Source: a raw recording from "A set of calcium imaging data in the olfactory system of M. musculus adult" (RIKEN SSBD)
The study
Two-photon calcium imaging in living adult mice, comparing activity during nasal airflow and during odors at several dilutions, in sensory neurons, their axon terminals in olfactory bulb glomeruli, and mitral/tufted cells.

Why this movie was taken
It is one of many recordings, in a series of odor trials, and was not chosen for what it shows. The mouse is tracheotomized, with artificial sniffing (inferred, one cycle per 0.6 s). GCaMP3, brighter when calcium rises, is in mitral/tufted cells (dendrites in glomeruli, inferred). Odor: para-anisaldehyde, 1:100 (inferred from the file name). Stimulus times are not recorded; onset near 55 s is inferred from sampled trials of the series, offset unknown. Both panels show the same 509 µm square field. Left: fluorescence in gray. Right: dF/F against the 48-53 s mean; black no change, red to yellow to white increases, blue to cyan decreases. 88 frames, 0.429 s apart, 3-frame running mean, 39.9-77.3 s of an 81 s recording. No motion or bleaching correction; single sniffs cannot be resolved and flicker or banding may be aliasing.

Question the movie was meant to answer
Does fluorescence in this field change around the inferred odor time, and if so where, in which direction and for how long?

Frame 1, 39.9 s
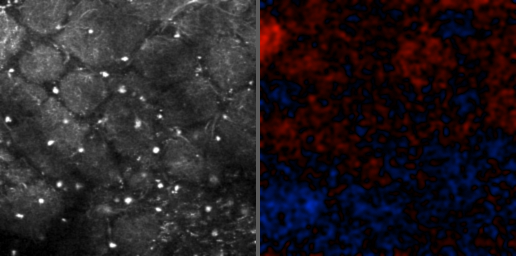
This is the surface of a living mouse olfactory bulb, where the rounded territories about 90 µm across, separated by darker gaps, are glomeruli. In each one, axons of sensory neurons that express the same odorant receptor release glutamate onto the dendritic tufts of mitral and tufted cells. GCaMP3 in those output neurons reports calcium entering through receptors and voltage-gated channels, so a brighter glomerulus suggests stronger excitation, while dimming may reflect inhibition by periglomerular and other local interneurons. The fine fibres curving along glomerular borders are probably dendrites. The compact bright spots could be strongly labelled cell bodies or autofluorescent material, and their brightness alone does not show activity.

Para-anisaldehyde should recruit only glomeruli whose receptors bind it. Because artificial sniffing moves air through the nose, and sensory neurons are known from other work to respond to airflow as well, the odor response would have to emerge from ongoing activity.

The field is now about 15 s before the inferred odor onset. Most glomeruli sit close to their later baseline; one at the left edge is modestly above it. The broad split, slightly higher above and lower below, crosses glomerular borders, so it more likely reflects aliased sniff rhythm or slow drift than odor-specific signaling.

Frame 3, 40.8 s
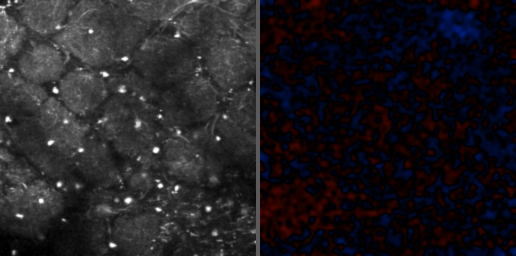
The output neurons are still in their pre-odor state, and the mild elevation of 0.9 s ago has mostly gone. The mitral/tufted tuft in the left-edge glomerulus has fallen stepwise to near baseline, a pace GCaMP3 could follow if a brief airflow-driven calcium rise were being cleared. One fall cannot separate that from sampling at a different sniff phase.

The broad upper-lower split has also dissolved, and the lower-left glomerular region has gone from below baseline to slightly above it. So fast a reversal argues against the slow drift I offered earlier. It fits aliasing better: frames every 0.43 s sampling a 0.6 s sniff would beat at about 1.5 s, with rows scanned at different phases.

A glomerulus-sized patch at the upper right behaves differently, remaining below baseline and standing out more clearly. Its tufts may have been less active than just before the odor, though local inhibition or a small focus shift cannot be told apart here.

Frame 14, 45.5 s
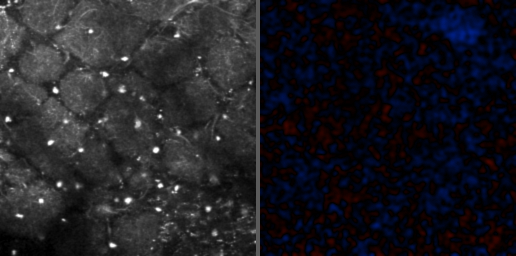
The output neurons remain in fluctuating pre-odor activity, with no lasting recruitment of any glomerulus. The tufts in the lower-left glomerulus rise above baseline and fall below it repeatedly, about every 1.5 s, ending near baseline. That matches the expected beat between frames and sniffs, so a sniff-locked calcium rhythm sampled at changing phases is probable.

The upper-right glomerular patch is not steadily depressed: it returned to near baseline around 42.5-43.3 s, and again briefly at 44.2 s, before dimming to about 7-8% below baseline now. Such slower, irregular swings, in one sharply bounded territory, do not fit the simple 1.5 s beat. Its tufts may alternate between weaker and stronger drive, perhaps through local inhibition, although small focus shifts remain possible.

A darker glomerulus near the centre rose faintly around 43.3-44.6 s, then settled. Such brief, weak swings set the background that any odor response must exceed in size and duration.

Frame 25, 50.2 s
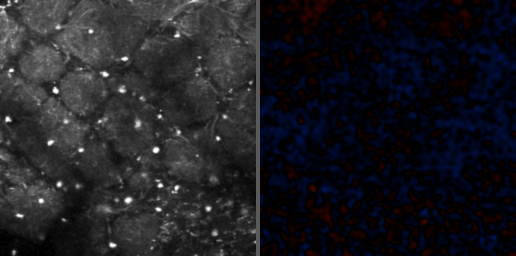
The output neurons are still in pre-odor activity, but the upper-right glomerular patch leaves its low state quickly. Its tufts are well below baseline through 46.3 s, reach it by 47.2 s, sit slightly above at 47.6 s and have not returned to the deep low by 50.2 s. A switch within about a second in one glomerulus-sized territory, while the surrounding anatomy holds still, makes a focus shift less likely, though not excluded. Sister mitral/tufted cells are known from other work to be coupled within a glomerulus, so shared excitation returning, or local inhibition lifting, could raise their calcium together. Being near baseline from 48 s is partly built in, because those frames help define it.

Elsewhere the swings stay weak and brief: the lower-left tufts dip, rise at 48.5 s and dip again, while dim glomeruli right of centre rise at 49.4 s and fall below baseline by 50.2 s. These still fit sampled sniff rhythm, with no sustained recruitment.

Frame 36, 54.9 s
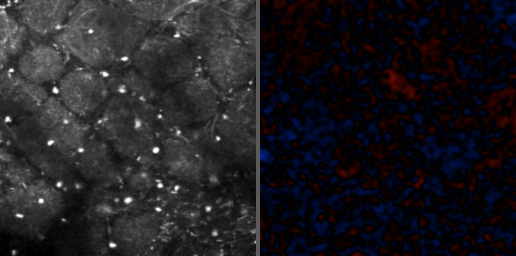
The output neurons are still mostly in weak, fluctuating activity, but one small territory may be starting to separate from it. At 54.9 s, a patch roughly half a glomerulus wide, beside the dark glomerulus above centre, is the clearest rise in the field, at only about 6-10%. The same place brightened faintly at 51.1 s and faded, so this could be another spontaneous or sniff-linked swing. It could also be early odor drive to a small glomerulus or to dendrites along its border. The inferred onset is near 55 s and the running mean blends neighbouring frames, so only persistence can decide.

Elsewhere, glomerular swings still reverse. The upper-right patch dips again, to about 6% below baseline at 52.4 s, and recovers by about 53 s; its return to low calcium supports repeated switching of one glomerular unit rather than a single lifted inhibition. Dim tufts on the right rise at 51.1 s and are below baseline by 53.2 s, and the right-hand glomerulus brightens slightly at 52.4-53.7 s, then settles.

A compact structure at the left edge differs, dropping by 51.9 s and remaining about 10% low through 54.9 s. Because it precedes the inferred onset, an odor response is unlikely; calcium clearing in one cell or process, or a slight focus shift, is possible.

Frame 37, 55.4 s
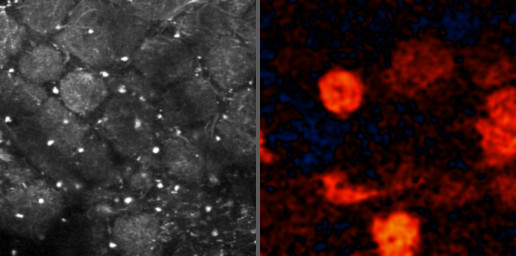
The odor response has probably begun: within one frame interval, the mitral/tufted tufts of several separate glomeruli rise together, well beyond any earlier swing. The glomerulus near the bottom (about 45%), the round one left of centre (about 34%) and the right-edge territory respond most, and the first two also brighten visibly in raw fluorescence. A curved territory above the bottom glomerulus joins them, while many neighbours barely change.

Sharp glomerular borders with steady anatomy argue against focus shift or aliasing. They fit para-anisaldehyde activating particular receptors, whose sensory axons release glutamate onto these tufts; calcium then enters through receptors and voltage-gated channels. The running mean blurs exact onset and recruitment order, and rows scanned later in a frame can catch the odor first.

The dark glomerulus above centre now rises more weakly across its width. The patch beside it persists and edges up to about 9%, far short of the steep rises elsewhere, so it remains undecided between early odor drive and background. The left-edge structure reverses from low to high, suggesting it is functional. The slight dimming left of centre is too small to call inhibition.

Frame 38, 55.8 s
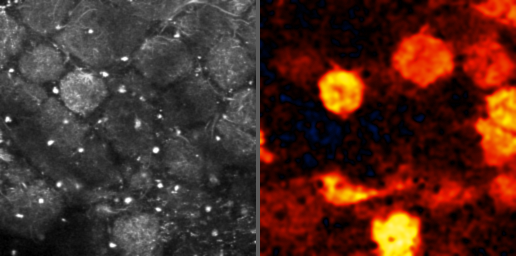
The odor response is strengthening and spreading to more glomeruli. Mitral/tufted tufts in the left-of-centre, bottom and right-edge glomeruli climb further, while the dark glomerulus above centre goes from a weak, ragged rise to filling its whole outline and brightens in raw fluorescence. Its right-hand neighbour and tufts at the upper-right corner join. The right-edge territory now shows a narrow cleft, so it may be two adjoining glomeruli.

Glomeruli that lagged may receive weaker or later sensory input, perhaps from lower-affinity receptors, or need local excitation to build. The running mean stretches every rise, so the recruitment order is tentative.

The spread is still selective: the glomerulus just below this upper pair stays near baseline, which argues against general arousal or light spilling from neighbours. A thin process leaving the top of the dark glomerulus also rises, probably a dendrite carrying calcium beyond the tuft. The dimming left of centre persists but remains too weak to call inhibition.

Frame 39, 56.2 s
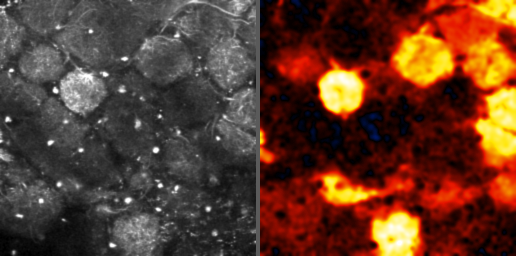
The odor response is still building, and the later-responding glomeruli are now catching up. The tufts in the dark glomerulus above centre and in its right-hand neighbour go from modest to strong elevation within one frame, from about 41 to 69% and 30 to 63%. The left-of-centre and right-edge glomeruli climb steeply too, while the bottom glomerulus and the curved territory above it gain only about a third on their previous level, so those first responders may be nearing a plateau. Continued sensory glutamate release, local excitation and slow indicator kinetics could all sustain the climb.

A broad territory above and between the upper pair, near baseline 0.4 s ago, is newly elevated to about 35%. It includes the upper-right patch that swung on its own before the odor, so it is probably a late-recruited glomerulus; dendrites of responding cells crossing it and some out-of-focus light are possible additions. Light spread alone is unlikely, because the glomerulus just below the pair remains near baseline.

The process above the dark glomerulus strengthens with its tuft, supporting a dendritic link. The faint dimming left of centre is patchier, which weakens the case for inhibition.

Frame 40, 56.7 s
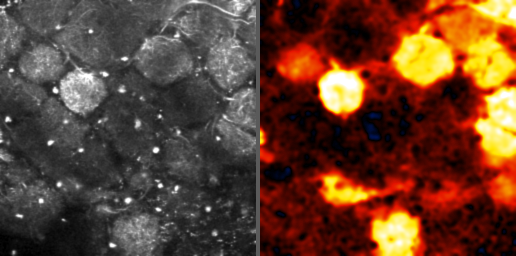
The odor response is still growing, but now unevenly: the first responders are levelling off while a weaker one joins. The mitral/tufted tufts in the glomerulus up and left of the strongest responder go from about 21 to 40% elevation across their whole outline, perhaps because their receptors bind para-anisaldehyde weakly and excitation takes several sniffs to build. The dark glomerulus, its right-hand neighbour, the territory between them and the right-edge pair climb further. The bottom glomerulus has already passed its peak, slipping from about 121 to 115%, and the curved one above it holds near 68%, consistent with a plateau in calcium or indicator or with early adaptation.

The strongest glomerulus still rises, most in its upper part around a less elevated core. Its tufts may receive uneven sensory input, though differing baseline fluorescence could also shape this ratio. The short process at its top strengthens too, probably a dendrite sharing its calcium rise.

The compact bright spots bordering this glomerulus stay near baseline, favouring autofluorescence or undriven cells. The small dimmed patch below and right of it persists, so weak local inhibition remains possible but unproven.

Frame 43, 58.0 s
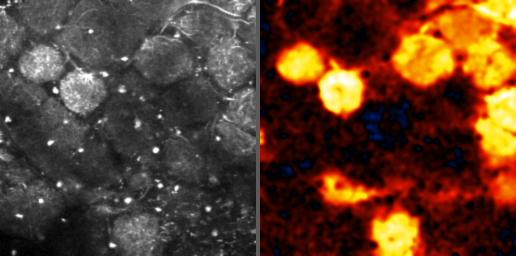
The odor response is changing from spreading to diverging: the late glomerulus climbs steeply while the earlier ones all start to sag. Its mitral/tufted tufts, up and left of the strongest responder, reach about 72% by 57.5 s, brighten clearly in raw fluorescence, then climb only a little more, to 79%. So large a late rise weakens my suggestion of simply weak receptor binding; delayed sensory input, slowly facilitating glutamate release, or early inhibition giving way could also explain it.

The dark glomerulus above centre has lost about a quarter of its 56.7 s peak. The bottom, right-edge, right-hand and curved glomeruli are roughly 15-20% below theirs, and the strongest responder about 14%. Receptor adaptation, presynaptic inhibition of sensory terminals or a falling odor concentration could each reduce drive, but the late riser, and the territory above the upper pair, which still holds its maximum, argue against a uniform loss of input.

The dimmed patch below the strongest responder widens into a broken, roughly glomerulus-sized ring, about 2% below baseline. This strengthens the case for local suppression, although background fluorescence is also dropping nearby, so slow drift remains possible.

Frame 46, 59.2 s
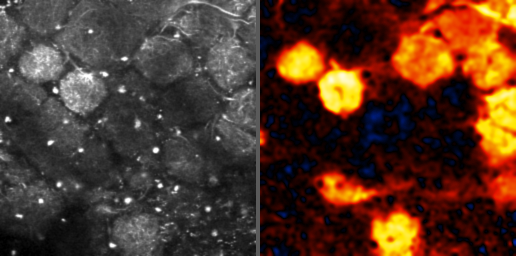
The odor response is moving into a shared decline whose pace is graded between glomeruli. Since 58.0 s, mitral/tufted tufts in the dark glomerulus above centre, the territory beside it, the bottom glomerulus and the right-edge pair have each lost about a fifth to a quarter of their elevation. The strongest responder, its right-edge counterparts' upper neighbour and the curved territory have lost 11-15%, and the late responder less than a tenth. A falling odor concentration could do this if receptors differ in affinity; adaptation of sensory neurons or presynaptic inhibition acting to different degrees could too. In other work, glutamate input onto mitral/tufted dendrites adapts in some glomeruli while it facilitates in others during the same odor (PMC8059884), which would suit both the early decliners and the late responder.

The dimmed ring below the strongest responder deepens to about 4% below baseline and closes further, and has now lasted about 2 s, longer than the sniff-linked swings. Sustained suppression of those tufts is therefore more plausible, either by lateral inhibition or because their own sensory axons release less glutamate than during plain airflow. However, smaller dim patches also grow below the upper pair and farther down as the surrounding weak elevation fades. Loss of diffuse neuropil signal or baseline drift could contribute, so the mechanism remains unproven.

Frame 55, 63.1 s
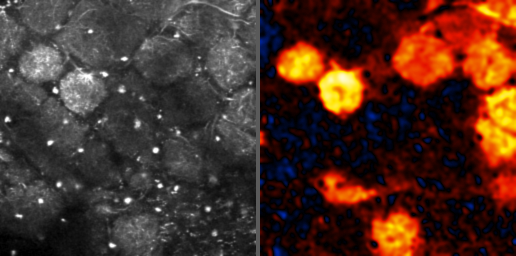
The odor response has settled into a sustained, slowly declining phase. About 8 s after onset, mitral/tufted tufts in the strongest, late-responding and right-edge glomeruli remain at about 60-85%, having lost 10-20% since 59.2 s. The bottom glomerulus and the curved territory above it have eased more, by about a quarter. GCaMP3 signals are known to decay within about a second or so once calcium clears, so a lingering indicator alone cannot hold this plateau; continued sensory drive with each sniff is probable.

The dark glomerulus above centre keeps falling, but more slowly than before, its right-hand neighbour holds better, and the territory beside them has halved. That fits adaptation or presynaptic inhibition that differs between glomeruli, more than odor removal, which should pull all of them down.

The dimmed ring has become more broken, but its mean depth, about 3% below baseline, is little changed and has now lasted some 5 s, so sustained suppression of those tufts still stands; lateral inhibition and reduced sensory glutamate remain alternatives. A second dim patch near the right-edge glomeruli peaks at 62.3 s and mostly clears by 63.1 s, which resembles the earlier background swings.

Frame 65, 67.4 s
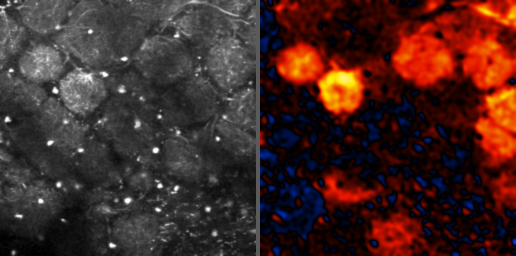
The odor response declines slowly for about 3 s, then drops sharply in the lower half of the field. Until 66.6 s, tufts in the late-responding, bottom, right-edge, strongest and dark glomeruli all ease by roughly 15-25%, so the strongest responder is no longer holding better than the rest. That fits continued sensory drive under gradual adaptation or presynaptic inhibition. The glomerulus at the upper-left corner, near baseline when the others were strongest, does the opposite and creeps up to about 11%, a slow recruitment while the odor response is still on.

By 67.4 s, the bottom glomerulus and the curved territory above it have lost about half of their elevation within one frame, and the small territory below the right-edge pair also fades. The dark glomerulus holds. Odor removal, or a weaker sniff, is now plausible: calcium entry would stop and GCaMP3 would decay within about a second. Because rows are probably scanned top to bottom, lower glomeruli could show such a fall first, so this need not mean they shut off earlier.

The lower-left tufts dip at 64.4 s, recover, and dip again now, so sniff-linked flicker remains an alternative; only a continuing fall would establish odor offset.

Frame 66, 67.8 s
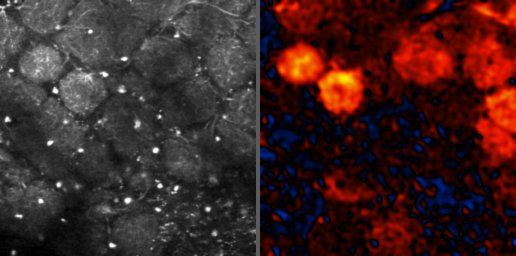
The odor response is now probably ending, because the fall that began in the lower glomeruli reaches the upper ones within one frame. Mitral/tufted tufts in the dark glomerulus above centre, its right-hand neighbour and the right-edge pair lose about a third or more of their elevation, while the bottom glomerulus and the curved territory above it fade further. The lower-left tufts partly recover at the same time, so sniff-linked flicker is a weaker explanation. Loss of sensory glutamate release, followed by calcium clearance and GCaMP3 decay, fits this nearly shared decline, although the running mean blurs its order.

The change is not uniform: the late responder barely moves, the strongest glomerulus loses about a quarter, and the upper-left corner glomerulus rises from about 11 to 17%. The late responder was also slow to rise, so its sensory input may lag at both ends, perhaps through slower odor clearance at its receptors; persistent local excitation is another possibility.

A new dim patch up and right of the bottom glomerulus could be post-odor suppression, but one frame cannot separate it from background swings.

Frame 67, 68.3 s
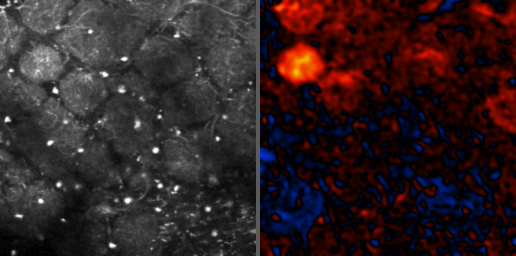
The odor response is now collapsing in nearly every responding glomerulus except the late responder. Mitral/tufted tufts in the strongest glomerulus drop from high to weak elevation and dim in raw fluorescence. The right-hand neighbour of the dark glomerulus and the lower right-edge territory approach baseline, as does the bottom glomerulus. Sensory glutamate release has probably stopped across most receptor types. So steep a fall, even after smoothing, may combine calcium clearance with sniff phase or local inhibition.

The strongest glomerulus now parts from the late responder, which remains high across its whole outline. That selectivity strengthens the case for slow odor clearance at its receptors or persistent local excitation, rather than indicator decay. The upper-left corner glomerulus, hardly recruited at the height of the response, climbs further to about 23% just as its neighbours fall, as an offset response or release from inhibition would. A curved strip in the dark glomerulus and another along the top of the strongest one outlast the surrounding tuft, perhaps as dendrites clearing calcium more slowly.

The lower-left tufts fall below baseline, and the dim patch near the bottom glomerulus persists. Post-odor suppression is possible, but the lower-left region has flickered throughout.

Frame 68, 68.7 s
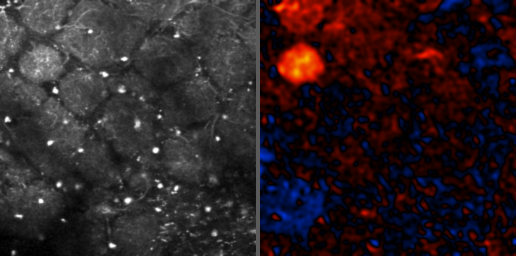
The odor response has now ended in most glomeruli, leaving activity concentrated in a few at the upper left. Mitral/tufted tufts in the strongest glomerulus go from weak elevation to baseline within one frame, and the right-edge pair also reaches baseline. This completes the fall expected when sensory glutamate release stops and calcium is cleared.

The late responder eases only slightly, from a level it has held since well before the fall. The upper-left corner glomerulus is also elevated, but for another reason: it was recruited only as the others declined, and now sits near its maximum. Slow odor clearance at its receptors or persistent local excitation could hold the first; an offset response or release from inhibition better suits the second.

The strip along the top of the strongest glomerulus has vanished, weakening the case for slow dendritic clearance there, but the one in the dark glomerulus persists as its tuft fades.

The patch near the bottom glomerulus breaks up, favouring background flicker over suppression. The dark glomerulus's right-hand neighbour, a strong responder a moment ago, is the first to dip below baseline, by about 4%. That could be early post-odor inhibition, or sensory neurons adapted by the odor and giving less airflow-driven input.

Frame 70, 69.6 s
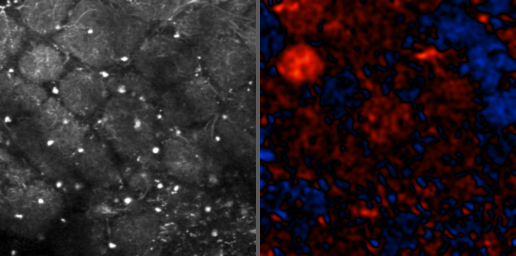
The bulb is moving from odor offset into an after-phase in which glomeruli settle on different sides of baseline. The late responder's mitral/tufted tufts now fall steadily, from about 42 to 23% elevation, and the upper-left corner glomerulus eases too. A gradual fall fits sensory drive or local excitation finally fading, slower than GCaMP3 decay alone. The strip in the dark glomerulus outlasts its tuft for another second, supporting a separate dendrite or process that stays active or clears calcium slowly.

The dip in the right-hand neighbour deepens to about 8% below baseline, and dimming spreads frame by frame to the upper right-edge responder (about 11%) and the upper-right patch (about 9%). The patch reached that depth before odor, but the two responders never did, so post-odor inhibition or weaker airflow input to adapted sensory neurons is probable in them.

The strongest responder slips faintly below baseline, while the glomerulus below and right of it, where the dimmed ring lay, rises about 7%. Its tufts turned from dimmed to raised within about a second of the odor response ending, and by more than they swung before odor. That timing favours release from lateral inhibition, or return of sensory input suppressed during the odor. The lower-left dip is shallowing, as in its earlier flicker.

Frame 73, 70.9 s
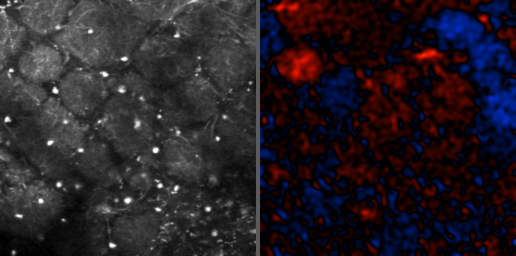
The bulb is now in a mixed after-phase, with some responders suppressed while the late responder stays active. The strongest responder's mitral/tufted tufts sink further, to about 5% below baseline, until the dip fills most of their round outline. The right-hand neighbour, the upper right-edge responder and the upper-right patch are 9-13% down, the patch now deeper than in its pre-odor swings. Post-odor inhibition could do this, as could adapted sensory neurons responding less to airflow, since the baseline includes airflow-driven activity. Glomeruli between them remain slightly elevated, which argues against uniform bleaching.

The late responder drops by 70.0 s, then holds at a modest 14%. A branched, brighter core persists within it, perhaps the tufts still receiving input or sustained by local excitation. The strip in the dark glomerulus also persists.

The glomerulus below and right of the strongest responder holds at about 5-6%, so its rise after odor offset outlasts a sniff-linked swing; release from inhibition remains a reasonable reading. The lower-left dip deepens at 70.4 s and largely clears by 70.9 s, again resembling sniff-linked flicker.

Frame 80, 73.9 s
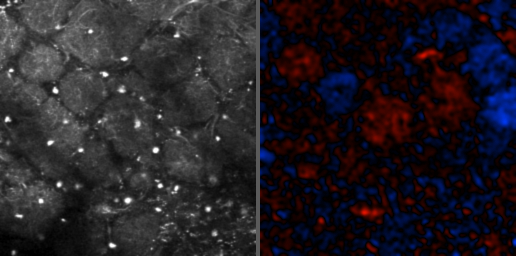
The bulb's after-phase now divides into suppressed former responders and mildly active glomeruli that the odor had largely spared. The late responder's mitral/tufted tufts first rebound from about 14 to 26% at 71.3 s, well short of their odor response, then drop to a weak, nearly level remnant of 7% by 72.6 s. Slow odor clearance alone would not produce a rebound, so a burst of local excitation, or drive sampled at a different sniff phase, is probably involved.

The strongest responder stays about 5% below baseline, and its dip sharpens to its own outline, favouring glomerulus-specific inhibition or adapted airflow input. The glomerulus below and right of it, near the dimmed ring, is raised more evenly across its outline by 73.4-73.9 s. The one below the dark glomerulus, whose upper part was slightly dimmed during the odor, rises to about 9% by 71.7 s and stays up. Release from suppression is plausible in both, and slow drift is a weaker alternative because their suppressed neighbours move the other way.

The persistent strip now seems to join this lower glomerulus by a thin stalk, so it may be a dendrite of its cells rather than the dark glomerulus's.

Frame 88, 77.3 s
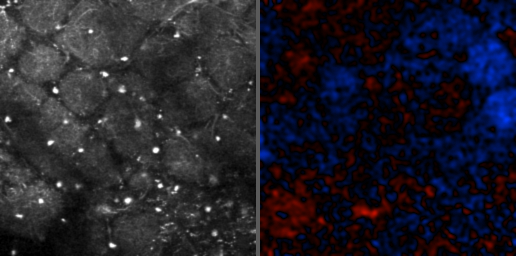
The bulb's mild rebound is fading while suppression of former responders persists. Mitral/tufted tufts in the glomerulus below the dark one stay elevated through 75.2 s, with their rise drawing into the upper part, then fall almost to baseline by 77.3 s, as does the glomerulus near the earlier dimmed ring. This transience fits release from inhibition better than one-way drift, though a spontaneous swing is not excluded.

The strip in the dark glomerulus loses its stalk and most of its signal by 75.2 s while the lower tuft remains active, so my dendritic link between them looks weaker. The late responder reaches near baseline around 75.6 s, with only a faint flicker afterward.

Right-edge territories remain clearly depressed, down to about 15% below baseline, consistent with lasting inhibition or adapted airflow input. The strongest responder's dip also holds, at about 5-6%. It stands out less only because the field around it has sunk by about 1%, perhaps through slow bleaching or drift too small to explain either dip. The lower-left tufts' rise at 77.3 s resembles their pre-odor flicker.

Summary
Sensory axons release glutamate onto mitral/tufted dendrites in each glomerulus, where local interneurons can restrain the excitation; GCaMP3 reports the resulting calcium. Each glomerulus mostly receives axons expressing one receptor. From 39.9 to about 55 s, the output neurons fluctuated weakly, partly in a pattern matching sniffs sampled at changing phases. At 55.4 s, tufts in several separate glomeruli rose together. More joined by 56.7 s, and the late responder at the upper left became strong by 57.5 s, while many neighbours stayed near baseline. This selectivity fits receptor-specific input.

From about 57 s, the early responders all declined at graded rates: by 59.2 s the dark glomerulus had lost about 40% of its peak, the bottom and right-edge ones about a third, the strongest about a quarter and the late responder under a tenth. Differing adaptation, facilitation or inhibition could produce this; glutamate input to such tufts is known to adapt in some glomeruli and facilitate in others (PMC8059884). Most signals fell sharply between 67.4 and 68.7 s, probably at odor offset. The late responder outlasted them, rebounded weakly at 71.3-71.7 s and neared baseline around 75.6 s. Several former responders, chiefly at the right, ended below baseline.

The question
The movie answers this largely. Fluorescence clearly rises in particular glomeruli at the inferred odor time: 54.9 s shows almost none of this pattern, 55.4 s shows it beginning, and peaks of about 55-130% come by 58 s. Most responders stay elevated for about 12-13 s, until 67.4-68.7 s; the late responder lasts until about 75 s. Decreases are much smaller. A ring-shaped patch sits 2-4% below baseline from about 58 s until the offset, then turns to a rise of about 7%. After odor, former responders at the right fall to about 10-15% below baseline and the strongest to about 5%. Two other recordings of the same field and odor repeat the responding glomeruli, the onset and offset to within about a frame, the ring and the later dips. That makes stimulus-locked activity very likely and chance swings or drift unlikely. Without recorded stimulus times or an air-only control, the odor itself is still an inferred cause, and calcium alone cannot tell inhibition from reduced sensory input.

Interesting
1. The upper-left corner glomerulus is near baseline until about 61 s, creeps to 11% by 67.4 s and peaks near 23% at 68.3 s, just as the others collapse. The two other recordings show the same. It could combine slow recruitment with an offset response or release from inhibition; the timing is clear, the cause uncertain. Varying odor duration, with recorded valve times, would test whether the peak follows offset.

2. The late responder starts late and ends late in all three recordings, so its timing is a property of that glomerulus. Slowly facilitating sensory glutamate or persistent local excitation could explain it. Its rebound is less secure, being weak in the second recording and absent in the third. Imaging sensory terminals and mitral/tufted tufts together would show where the delay arises.

3. The ring glomerulus dims while its neighbours are driven, then rises within about a second of offset, as lateral inhibition and its release would predict. However, other work found that suppressed calcium in these tufts was nearly always accompanied by reduced glutamate input (PMC8059884), so weaker sensory release is an equal candidate. The same choice applies to the responders left below baseline. Imaging glutamate with calcium, airflow pauses and local blockade of GABA receptors could separate them.

